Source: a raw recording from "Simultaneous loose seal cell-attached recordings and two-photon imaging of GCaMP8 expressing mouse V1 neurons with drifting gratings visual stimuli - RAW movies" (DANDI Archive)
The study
The authors express jGCaMP8 calcium sensors in layer 2/3 neurons of mouse primary visual cortex (AAV, synapsin promoter). They image cell bodies and neuropil by two-photon microscopy while a loose-seal pipette records one neuron's action potentials, to test how quickly and reliably fluorescence reports spikes.

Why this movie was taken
It is one of many such recordings across sensors, mice and cells, not chosen for what it shows. Lightly anaesthetised male mouse 471994, sensor jGCaMP8f (brighter when calcium rises), about 102 µm deep. Top panel: fluorescence. Bottom panel: dF/F of the same field against each pixel's 25th percentile in the clip, black -15.1% to white +114.8%. The recorded cell, a putative pyramidal neuron, is about 23% from the left and 45% from the top of each panel. Full-field gratings (1 Hz) drift at 1.8-3.8 s (270 deg), 5.8-7.8 (360), 9.8-11.8 (270), 13.8-15.8 (270), 17.8-19.8 (135), 21.8-23.8 (90), 25.8-27.8 (180) and 29.8-31.8 (90). Clip 0-32.8 s, 201 frames, each averaging 20 raw frames at 122 Hz (about 0.16 s), so faster changes are blurred. Pixels 0.39 µm. Smoothed; motion and bleaching not corrected.

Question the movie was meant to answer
Does fluorescence in the recorded neuron and its surroundings change, when, and how does this relate to spikes and gratings?

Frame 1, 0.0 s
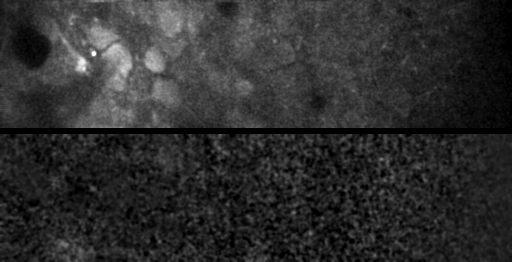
Layer 2/3 neurons of visual cortex lie here in a mesh of dendrites, axons and synapses, the neuropil. When a pyramidal neuron fires, each action potential opens voltage-gated calcium channels. The calcium that enters binds jGCaMP8f, which brightens within milliseconds to tens of milliseconds and dims as calcium is buffered and pumped out. Neuropil signal pools many fine processes, including local axons and dendrites, so it reports population activity more than any one cell. The gratings will test which neurons are driven by particular directions of motion, while the loose-seal pipette counts spikes in one of them.

At this moment, 1.8 s before the first grating, the network is mostly quiet. The recorded neuron, a bright curved soma among a cluster of labelled cell bodies, shows no clear calcium rise in dF/F, and the pipette detects no action potential from it. Its resting brightness reflects sensor expression as well as calcium, so it does not by itself mean firing. Only a faint, diffuse elevation in tissue below and to the left of it hints at spontaneous activity, though a small movement could also produce it. The round dark gap near the cluster is probably a blood vessel, which lacks sensor. Away from the cluster, the dF/F grain is mostly photon noise over dim neuropil.

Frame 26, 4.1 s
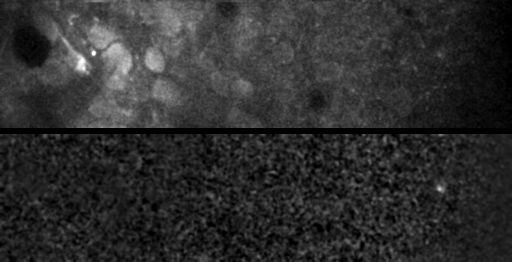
The recorded neuron fires two spikes at 1.0 s, in the blank before the first grating, and its soma answers weakly: by 1.15 s dF/F is up about 4% over the cell body but not over its neighbours. So little calcium signal per spike means that single spikes here sit close to the noise. Just before, at 0.8-1.0 s, a patch of tissue below and left of it and a thin process leading away from the patch light up strongly, and a bright process near the vessel brightens too. A spontaneous event probably recruits several elements at once.

The 270 deg grating (1.8-3.8 s) draws no spikes and no visible rise from the recorded neuron. A second, soma-sized patch, between the recorded cell and the vessel and distinct from the first, rises modestly at 2.0-2.3 s. It may be a cell or neuropil driven by this direction, but one trial cannot show it.

Far across the field a spot a few micrometres wide, probably a bouton or piece of dendrite, flashes at 0.2 s and again at 1.8 s, goes dark within about 0.3 s of grating onset, stays dark throughout the drift and relights at 4.1 s, 0.3 s after offset. The grating may silence it.

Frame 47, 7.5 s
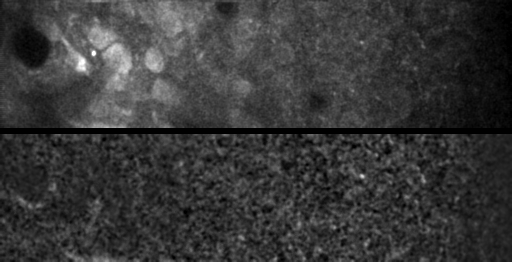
The small process far from the recorded cell is active in the blank between gratings and falls silent when the next one begins. Its calcium climbs to a strong peak at 4.6-4.75 s, is nearly gone by 5.25-5.4 s, rises again from 5.6 s, before the 360 deg grating, and fades within about 0.3 s of onset at 5.8 s, leaving it dark from 6.4 s. Both active spells fall outside the drift, so stimulus linkage, perhaps suppression during gratings, is as plausible as bursting of its own. A second spot at the nearby field edge brightens at the same moments, so the two are probably parts of one axon or dendrite.

Other brief, separate events suggest sparse spontaneous activity: faint soma-sized rises at 4.4-4.6 s, a thin process at 5.2 s and, during the 360 deg grating, another bouton- or spine-sized spot at 7.5 s.

The recorded neuron fires one spike at 5.7 s, just before the grating. Its soma rises by about 3%, too little to separate from the simultaneous rise in a neighbour, and this direction draws no spikes from it. The thin rims at 7.5 s under the vessel and beside the recorded cell follow tissue boundaries, so small tissue movement explains them better than calcium.

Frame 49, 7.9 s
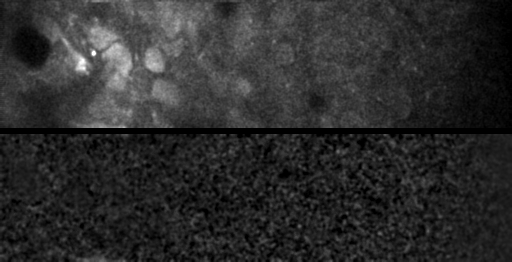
The population shows no calcium response to the end of the 360 deg grating at 7.8 s. The recorded neuron and its clustered neighbours stay at background in dF/F, and the pipette detects no spikes from the recorded cell.

The bouton- or spine-sized spot seen at 7.5 s is gone by 7.7 s. A brief calcium event cleared quickly by buffering and extrusion would do this, but it now looks less certain. By 7.9 s many fine puncta have faded while some soma outlines stand out more clearly, which suggests the tissue shifted slightly in depth and carried small processes out of the focal plane.

The same shift could explain why dF/F falls across nearly the whole field and why the rim under the vessel fades. The patch at the tissue edge below the cluster, strongest at 7.7 s, probably moved too. A drop in neuropil activity may contribute, but dimming this widespread is not good evidence for an offset response.

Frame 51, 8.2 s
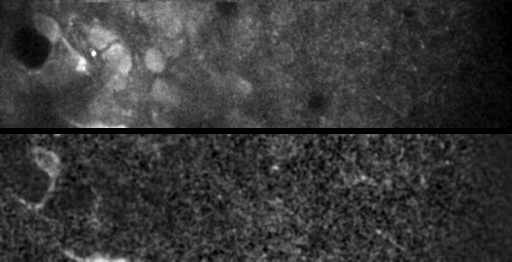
Most of the change after the 360 deg grating probably comes from tissue moving through the focal plane rather than from the network firing. Between 8.0 and 8.2 s, a cell body beside the vessel becomes sharply outlined. Its dF/F rises as a ring around a dimmer centre, as expected for cytoplasmic sensor largely excluded from the nucleus. A spike burst in that cell could do this, but the rise continues along the vessel wall, the vessel's outline narrows, and a labelled neighbour below the cluster changes shape. The tissue edge below the cluster brightens at the same time. Calcium alone would not reshape these structures, so the depth shift suspected at 7.9 s gains support.

Across the field, fine puncta and a thin oblique neurite reappear. Some may carry real calcium, but their simultaneous return fits refocusing better. The recorded neuron shows no soma-filling rise, and the pipette detects no spikes from it.

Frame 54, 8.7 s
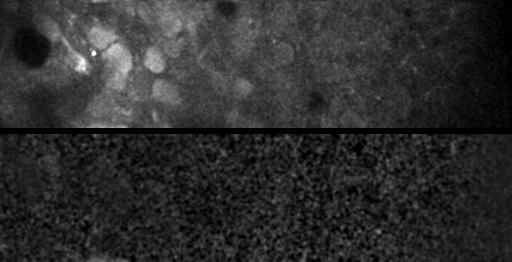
The tissue is settling back through the focal plane, with no sign of a population response in this blank between gratings. The cell body beside the vessel loses its dF/F ring by 8.4 s, leaving only a faint patch, and blends into its surroundings as the vessel's dark outline widens again. The tissue edge below the cluster stays bright through 8.4 s, then fades by 8.7 s. jGCaMP8f could dim this fast after a burst, but calcium decay would not restore the vessel's shape, so the return supports the movement reading.

By 8.7 s fine puncta and the oblique neurite have faded, dF/F is low nearly everywhere, and several dim somata have clearer outlines, much as at 7.9 s. This may be a rhythmic movement such as breathing, though one repeat cannot establish that.

A very faint, roughly soma-sized patch in mid-field at 8.4-8.5 s could be weak activity or refocusing. The recorded neuron stays at background, giving no evidence of a burst.

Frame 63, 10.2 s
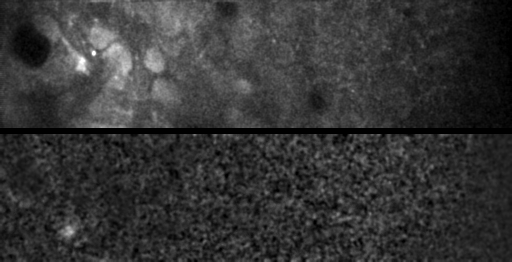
A few neurons are active spontaneously in this blank, while the recorded neuron shows no spikes and no soma-filling rise. At 8.9 s a cell body far from it lights up as a ring around a dim centre, as expected for cytoplasmic calcium excluded from the nucleus, and has nearly faded by 9.2 s. The main cluster holds its shape meanwhile, so a brief spike burst explains this better than refocusing.

The distant small process and its partner at the field edge become active together again, supporting one shared axon or dendrite. The main spot is clear by 8.9 s, about 1 s after the grating ended, stays high to 9.5 s, dips and partly recovers by 9.8 s. Given jGCaMP8f's fast decay, this probably needs repeated spikes or inputs. It then drops to a trace within about 0.4 s of the 270 deg grating's onset at 9.8 s, the same shutdown seen at the two earlier onsets.

By 10.2 s, 0.4 s into this second 270 deg grating, a soma-sized patch brightens sharply between the recorded cell and the vessel, where a weaker rise followed the first 270 deg onset. A direction-driven cell or its neuropil is now plausible. The vessel and cluster have changed outline too, but a local patch this bright is hard to explain by movement alone.

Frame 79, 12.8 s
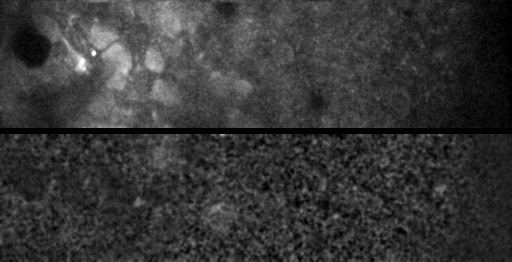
The second 270 deg grating drives a local response but not the recorded neuron, which fires no spikes in it. The soma-sized patch between the recorded cell and the vessel stays raised to 10.3 s, fades, and flashes again at 11.1-11.3 s, about one 1 Hz grating cycle later. It now has a crescent form, as expected for cytoplasm beside a dim nucleus. Firing once per cycle, as a phase-sensitive cell would, could explain this. Two bouton- or spine-sized spots far across the field, one at the edge, are also lit from about 10.7 s and peak at 11.8 s as the grating ends. The neuropil rises by roughly 10% in the grating's first second, which may be broad weak drive, though tissue outlines shift as well.

The far-edge process does the reverse. It stays dark until the grating ends at 11.8 s, relights by 12.0-12.1 s, peaks at 12.3 s together with its edge partner, and is much fainter by 12.8 s.

At 12.8 s a mid-field soma-sized patch with a brighter rim appears, probably a neuron firing a brief burst. A broader rise above the cluster, present since 12.3 s, may be somatic or neuropil calcium. Cell borders in the cluster also sharpen at 12.8 s, so refocusing may contribute to both, and to the small spot beside the recorded neuron.

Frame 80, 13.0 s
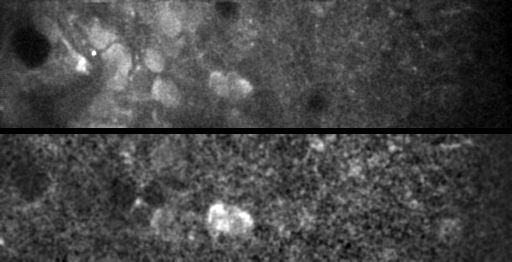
Two touching neurons in mid-field now fire strongly, probably in bursts, while the recorded neuron stays out of it. Their cell bodies rise together to near the top of the dF/F range within about 0.2 s and also stand out in raw fluorescence. The cell nearer the cluster was the patch with a brighter rim at 12.8 s, which strengthens the reading that it was already starting to fire. Brightness is strongest at their margins, as expected for cytoplasmic sensor excluded from the nucleus.

The neuropil brightens too, along with fine processes near the far edge, a faint soma-sized patch far away and a cluster neighbour, which shows a partial ring. This happens 1.2 s after the grating ended, so it is probably a spontaneous network event rather than a visual response. Spontaneous activity is known to become more correlated between layer 2/3 cells of mouse visual cortex under anaesthesia (PMC4338011).

The recorded neuron is dark only by contrast: its dF/F does not change while the field around it rises by about 14 percentage points, and the pipette detects no spikes. Cluster outlines also change, so refocusing probably explains part of the wider rise, but hardly the pair's large one.

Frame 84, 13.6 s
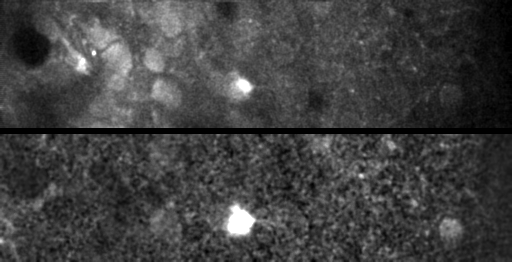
The two touching neurons part ways, which shows that they are not locked together even when they start a burst together. The one nearer the cluster holds its calcium to about 13.3 s and has fallen close to the level of the raised neuropil around it by 13.6 s, as expected when a brief burst ends and calcium is buffered and extruded. Its partner brightens further, saturates the dF/F range by 13.1-13.3 s and stays there. Because jGCaMP8f decays quickly, this plateau probably needs continued spiking, though clipping hides its peak and any nuclear dark centre. Short extensions from the soma, clearer at 13.4-13.6 s, are probably proximal dendrites filled with calcium.

The faint far-edge cell noted at 13.0 s grows to about 40% dF/F and stays elevated, with a rim in raw fluorescence, so it is probably active too. A branched patch of fine processes peaks at 13.3 s and largely fades by 13.6 s. The wider event is thus shrinking to a few cells before the next grating at 13.8 s, so that grating did not start it. The recorded neuron shows no spikes and no soma-filling rise.

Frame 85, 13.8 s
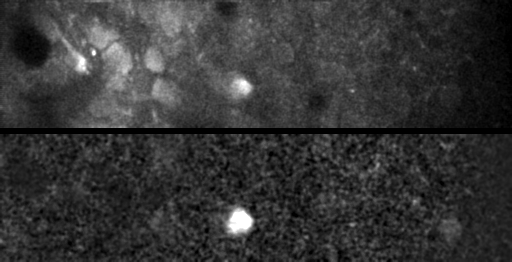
The strongly firing mid-field neuron is coming down from its burst. Its soma is still at or near the top of the dF/F range, but it has dimmed clearly in raw fluorescence and its lower margin is no longer fully saturated. Spiking has probably slowed or stopped, letting buffering and extrusion lower its calcium. The short extension and the faint thin process leaving the soma have almost disappeared. Thin dendrites, with more membrane per volume, usually clear calcium faster than somata, which would fit.

The far-edge cell fades too, and neuropil dF/F falls nearly everywhere, so the network event is ending. However, borders between cluster cells and a fine process near the vessel sharpen at the same time, so refocusing probably adds to the wider dimming and perhaps to the loss of the fine processes.

The third 270 deg grating is only just starting, too early to judge a response. The recorded neuron shows no soma-filling rise.

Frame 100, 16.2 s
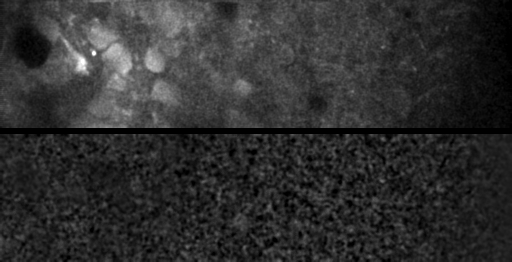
The mid-field neuron has stopped its burst and is clearing its calcium, while the third 270 deg grating recruits the same few local elements as the second. The neuron's dF/F falls steeply to 14.1-14.3 s, then more slowly, leaving a faint trace at 15.1 s and almost nothing by 16.2 s. The tail probably reflects slow clearance of a large calcium load, though a few late spikes could prolong it. Its steady fall during the drift gives no sign that this direction drives it.

The soma-sized patch between the recorded cell and the vessel flashes at 15.1-15.2 s as a bright crescent. It has now risen in all three 270 deg trials and not in the 360 deg one, so it probably marks a direction- or orientation-selective neuron. Two bouton-sized spots far across the field, one at the edge, are again lit during much of the drift. A spot in mid-field flashes once at 14.3 s, and a thin process near the far edge lights at 14.6 s.

The far-edge process blinks at 13.9 s as the grating starts, is dark from 14.4 s, and flashes at 16.1 s, 0.3 s after offset, again fitting suppression by the grating.

The recorded neuron fires no spikes in any of the three 270 deg trials, so this direction does not drive it.

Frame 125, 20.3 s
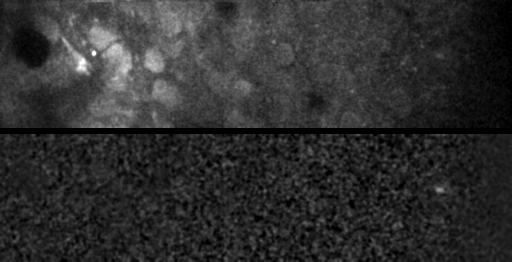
The neuron next to the recorded cell fires, probably in a short burst, while the recorded neuron stays silent. Between 17.4 and 17.7 s this neighbour's angular soma brightens in both dF/F and raw fluorescence to about 50%, strongest at its margin and tapering corners, as expected for calcium in cytoplasm and proximal dendrites. It falls by half within about 0.2 s, then more slowly, leaving a faint trace at 18.4 s. The rise stops at the cell's border and the pipette detects no spikes, so it does not come from the recorded neuron.

Also at 17.4-17.7 s, a distant soma-sized cell with a bright spot beside it, the far-edge process and a thin neurite light up. This precedes the 135 deg grating, so it is probably another spontaneous network event, smaller than that at 13.0 s.

During the grating, only a faint thin neurite (18.4 s) and a tiny spot (19.0 s) appear, giving no sign of a population response. The far-edge process goes dark as the drift begins at 17.8 s, stays dark throughout, and relights at 20.0-20.2 s, 0.2-0.4 s after offset. This repeats its behaviour in the earlier trials and favours suppression by gratings over bursting unrelated to them.

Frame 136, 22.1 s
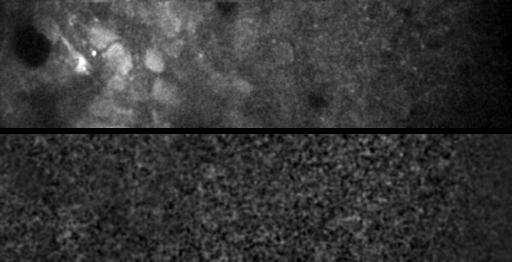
A mid-field neuron fires briefly, around the onset of the 90 deg grating, and the recorded neuron fires one spike just after it. At 21.8 s the mid-field soma brightens in both raw fluorescence and dF/F, with a ring-like form that fits cytoplasmic calcium around a dim nucleus. It is the member of the touching pair nearer the cluster, rising without its partner. The signal is largely gone by 22.1 s, as expected for a few spikes. Cortex responds to light only after tens of milliseconds, so this rise is probably spontaneous, as is a soma-sized patch nearby at 21.6 s.

The thin bright process between vessel and cluster also brightens along its length at 21.8 s, with the bright body at its end. A similar flash came at 1.0 s; calcium in a dendrite and its soma is likely, but movement of so bright a structure could look similar.

The far-edge process is active at 20.7 s and dark by 21.0 s.

The recorded neuron's spike comes at 22.0 s, about 0.2 s into the grating. Its soma is up by only about 2% at 22.1 s, while a diffuse rise spreads over the field, so fluorescence alone would not reveal it. The latency suits a visual response, but one spike cannot establish it.

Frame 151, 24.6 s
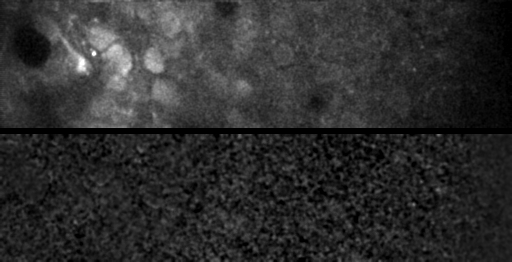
The first 90 deg grating coincides with the recorded neuron's strongest firing: three spikes at 23.1 s, 1.3 s into the drift, after the single one at 22.0 s. Its soma rises by about 5% at 23.3 s, its highest value so far, and is back near baseline by 23.4 s, as a fast sensor reporting a short burst should be. This direction may drive it, though chance remains possible with one trial. Three other elements rise at 23.3 s too: a neuron far away lights up as a ring around a dim nucleus, a soma below the cluster fills more faintly, and a process at the field edge near the vessel brightens. Such co-activation could be a shared response to one grating cycle or a small network event.

After the grating, at 24.1 s, the touching mid-field pair fires together, both cells as rings at about 40% dF/F. By 24.3 s only a diffuse patch remains of them. At 24.3 s a bouton- or spine-sized spot flashes, and the far-edge process, dark throughout the drift, relights with its edge partner 0.5 s after offset.

By 24.6 s the spot is gone and the process has nearly faded. Widespread low dF/F alongside sharper soma outlines again suggests a small focus shift.

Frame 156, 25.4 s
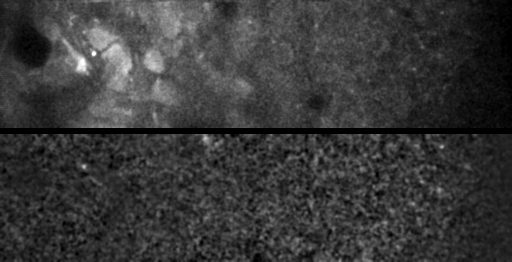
The network stays quiet through most of this blank, with no new soma-filling burst visible. The recorded neuron remains at background, and the pipette detects no spikes from it.

From 24.6 to 24.9 s, dF/F stays low almost everywhere, then recovers gradually by 25.4 s. Fine puncta become clearer over the same period, while the lower border between the recorded neuron and its neighbour blurs and cluster outlines change. Calcium would not reshape cell borders, so tissue settling back through focus probably explains most of the recovery. A modest return of neuropil activity could add to it.

At 25.4 s, two small spots stand out, one among the fine processes beside the cluster and one at the field edge beyond it. Calcium in boutons, spines or short dendritic segments could produce them, but refocusing is also plausible. Fainter far-edge spots are too weak to establish another burst. All precede the 180 deg grating, so it did not evoke them.

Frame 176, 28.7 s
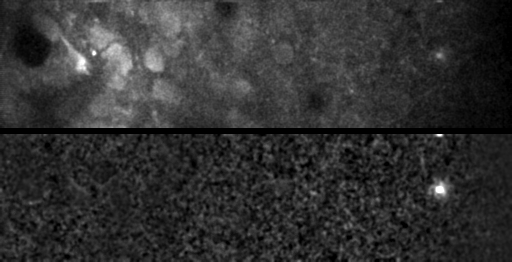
The process near the far field edge produces its strongest calcium rise so far, as the 180 deg grating ends at 27.8 s. Dark throughout the drift, it is rising by 28.0 s, saturates dF/F from 28.4 s and is still saturated, with a wider halo, at 28.7 s, along with its edge partner. Continued spiking or input probably sustains it. A compact spot with a halo could be a dendrite crossing the focal plane, though a thick bouton remains possible. A faint neurite near it may be a branch.

It has gone dark during every grating so far, whatever the direction, and usually returned within 0.2-0.5 s of offset. This looks like a neuron suppressed by gratings and released in blanks. In awake mouse visual cortex many VIP interneurons are suppressed by high-contrast gratings of all directions (PMC7591255), so an interneuron is a reasonable guess, but nothing here identifies the cell type.

At 25.9 s, just after grating onset, one member of the touching mid-field pair brightens with a short process while its partner does not, probably a brief burst, and has nearly faded by 26.6 s. At 27.2 s a mid-field patch and a distant soma light up briefly. The recorded neuron fires no spikes in this drift.

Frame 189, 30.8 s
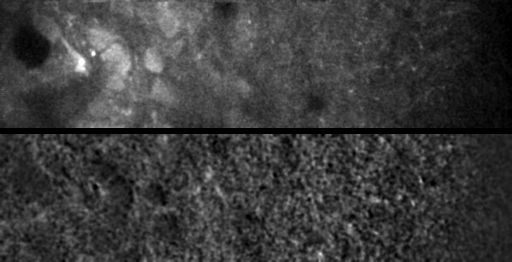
The far-edge process is ending its long burst and clearing its calcium. It dips sharply at 29.2 s and rebounds at 29.3-29.5 s, so at least two volleys of spikes or inputs make up the burst. The spot and its halo then shrink to a faint trace at 30.2 s and almost nothing by 30.5 s, with the edge partner fading alongside, further supporting one shared axon or dendrite. The final decline begins just before the second 90 deg grating at 29.8 s, so that grating did not start it, but the process once more stays silent as the drift proceeds. jGCaMP8f normally dims faster after single spikes, so dwindling spiking or slow clearance of a large calcium load probably stretches the decay.

Between 29.5 and 30.8 s the tissue slides sideways by about a quarter of a micrometre and stays there, which explains the paired bright and dark edges now outlining the cluster cells.

At 30.8 s, 1 s into the drift, mid-field streaks and puncta brighten together. Some may be neuropil activity, but the displaced tissue probably contributes. The neuron that flashed at 23.3 s shows no clear rise yet, though it is still earlier in the drift than then. The recorded neuron fires no spikes and shows no soma-filling rise.

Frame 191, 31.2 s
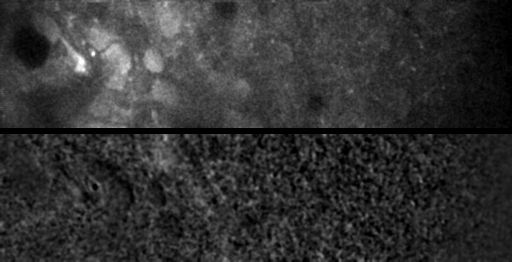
The network makes a small, patchy calcium rise about 1.2 s into the second 90 deg grating and then falls quiet. At 31.0 s, the mid-field processes that were brightening at 30.8 s form a stronger, curved group, with a slight rise in raw fluorescence. By 31.2 s they are almost gone. Brief input to dendrites or axons, or firing in a cell whose edge they outline, could do this, and jGCaMP8f decays fast enough.

Movement is a strong alternative: a thin rim appears along the tissue edge near the vessel only at 31.0 s, then dF/F drops nearly everywhere as somata become better outlined, the pattern that earlier accompanied depth shifts.

A soma-sized patch above the cluster stays modestly raised against that drop, so it may be weakly active, though refocusing could also lift it.

The neuron that flashed 1.5 s into the first 90 deg trial shows no clear ring at 1.4 s here, so its tuning remains unsupported. The recorded neuron, which fired four spikes in the first 90 deg trial, has fired none in this one so far and shows no soma-filling rise.

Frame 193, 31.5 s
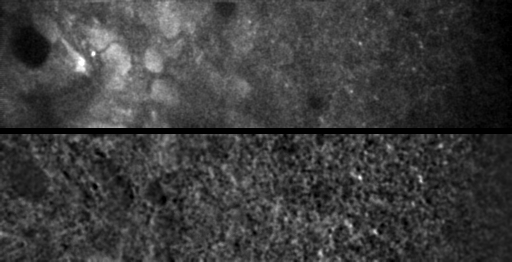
Several scattered bouton- or spine-sized structures brighten together late in the second 90 deg grating, but no neuron shows a clear soma-filling burst. A far-field spot is already rising at 31.3 s. By 31.5 s more small puncta stand out on the side away from the cluster, and some are also distinct in raw fluorescence. Calcium entering boutons or short dendritic segments could do this. However, neuropil dF/F recovers broadly over the same interval while some cluster somata look darker at their edges, so tissue settling back through focus probably explains much of it, as at 25.4 s. A single broad recovery does not show that the grating drove these processes.

The patch above the cluster weakens, so any activity there is ending. The neuron that flashed 1.5 s into the first 90 deg trial shows no ring through 1.7 s here, which makes its earlier flash more likely spontaneous, or at best an unreliable response. The recorded neuron fires no spikes, and its small fluctuations follow the surrounding field.

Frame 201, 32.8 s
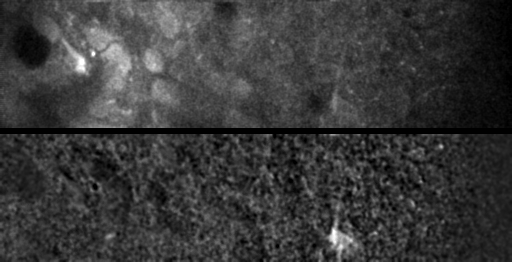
A previously inconspicuous neuron far from the recorded cell, near a second dark gap, starts firing in the blank after the last grating. Its soma and a tapering process, probably a proximal dendrite, are dark at 32.3 s, bright by 32.6 s and brighter at 32.8 s, in raw fluorescence too. Calcium throughout such a connected shape fits spikes invading soma and dendrite, and the continued rise suggests a burst. The cell lights up about 0.8 s after the grating ends, so spontaneous firing is more likely than a direct visual response. A faint streak at its margin at 31.7 s could be an earlier weak event or refocusing.

Earlier, the far-edge process relights at 32.1 s with its edge partner, 0.3 s after offset, and is nearly gone by 32.6 s. It has now been silent through the later part of all eight gratings and has returned in every blank, so suppression during gratings followed by release is the best reading. A process at the opposite field edge, near the vessel, also flashes at 32.1 s, as it did at 23.3 s.

The recorded neuron ends the clip without further spikes: none in the second 90 deg trial, against four in the first.

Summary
Layer 2/3 neurons spike, calcium enters their cytoplasm, and jGCaMP8f brightens, then dims as calcium is buffered and extruded. Here activity is sparse. The recorded neuron fires only seven spikes (two at 1.0 s, one at 5.7 s, one at 22.0 s, three at 23.1 s) and its soma brightens by only a few percent after them. The largest event comes in a blank. Two touching mid-field neurons rise together at 13.0 s; one falls to near the surrounding neuropil by 13.6 s, while its partner saturates dF/F and clears only by about 16.2 s. They fire together again at 24.1 s and singly at 21.8 and 25.9 s. A neighbour of the recorded cell fires at 17.5-17.7 s, a distant neuron at 23.3 s, and another through its soma and a tapering process at 32.6-32.8 s. Two elements follow the gratings: a far-edge process that is silent during them, and a soma-sized patch between the recorded cell and the vessel that rises in all three 270 deg trials. Some wider brightness changes, such as those at 7.5-8.7 s, accompany altered outlines, and the tissue slides by about a quarter of a micrometre near 30 s, so movement explains part of them.

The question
Yes, but weakly in the recorded neuron. Its soma rises about 4% after the two spikes and about 5% after the three, in the frame following the spikes and without its neighbours. The two single spikes are followed by 2-3% rises that cannot be told from the surroundings. In two other recordings of this set, three spikes gave roughly 8-20%, so this cell reports poorly at this frame averaging. Four of its seven spikes fall in the first 90 deg trial, none in the second or in the other directions, so tuning to 90 deg is possible but unproven. The surroundings change often. The far-edge process and the 270 deg patch are tied to gratings; the large somatic bursts are mostly in blanks. Neuropil brightens by about 4% on average in the second after grating onset, in six of the seven trials not overlapping the 13 s event, but movement may contribute.

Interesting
First, the far-edge process is dark or nearly so from 0.45 s after onset in all eight gratings, covering five directions, and relights within 0.2-0.5 s of seven offsets; after the 360 deg grating it is clear only about 1 s later. Its activity often falls as a grating begins. It is probably a process of a neuron suppressed by gratings, as many VIP interneurons are (PMC7591255), with or without a rebound at offset. Confidence is high about the pattern in this clip, low about the cell type. Varying contrast, duration and mean luminance, with an interneuron label, would test it.

Second, the patch near the recorded cell rises at 2.0-2.3, 10.2 and 11.3, and 15.1 s, all during 270 deg gratings, twice in one trial about one grating cycle apart. It is weak or absent for the other directions, apart from a late rise in the final blank. It is probably a direction- or orientation-selective cell. Confidence is moderate; more randomised trials with motion correction would test it.

Third, the touching pair fires together at 13.0 and 24.1 s but each member also fires alone. They may share input without tight coupling, which fits the raised spontaneous correlations known under anaesthesia (PMC4338011). Confidence is moderate about the pattern, low about the cause. Paired recordings and a simultaneous local field potential could test it.

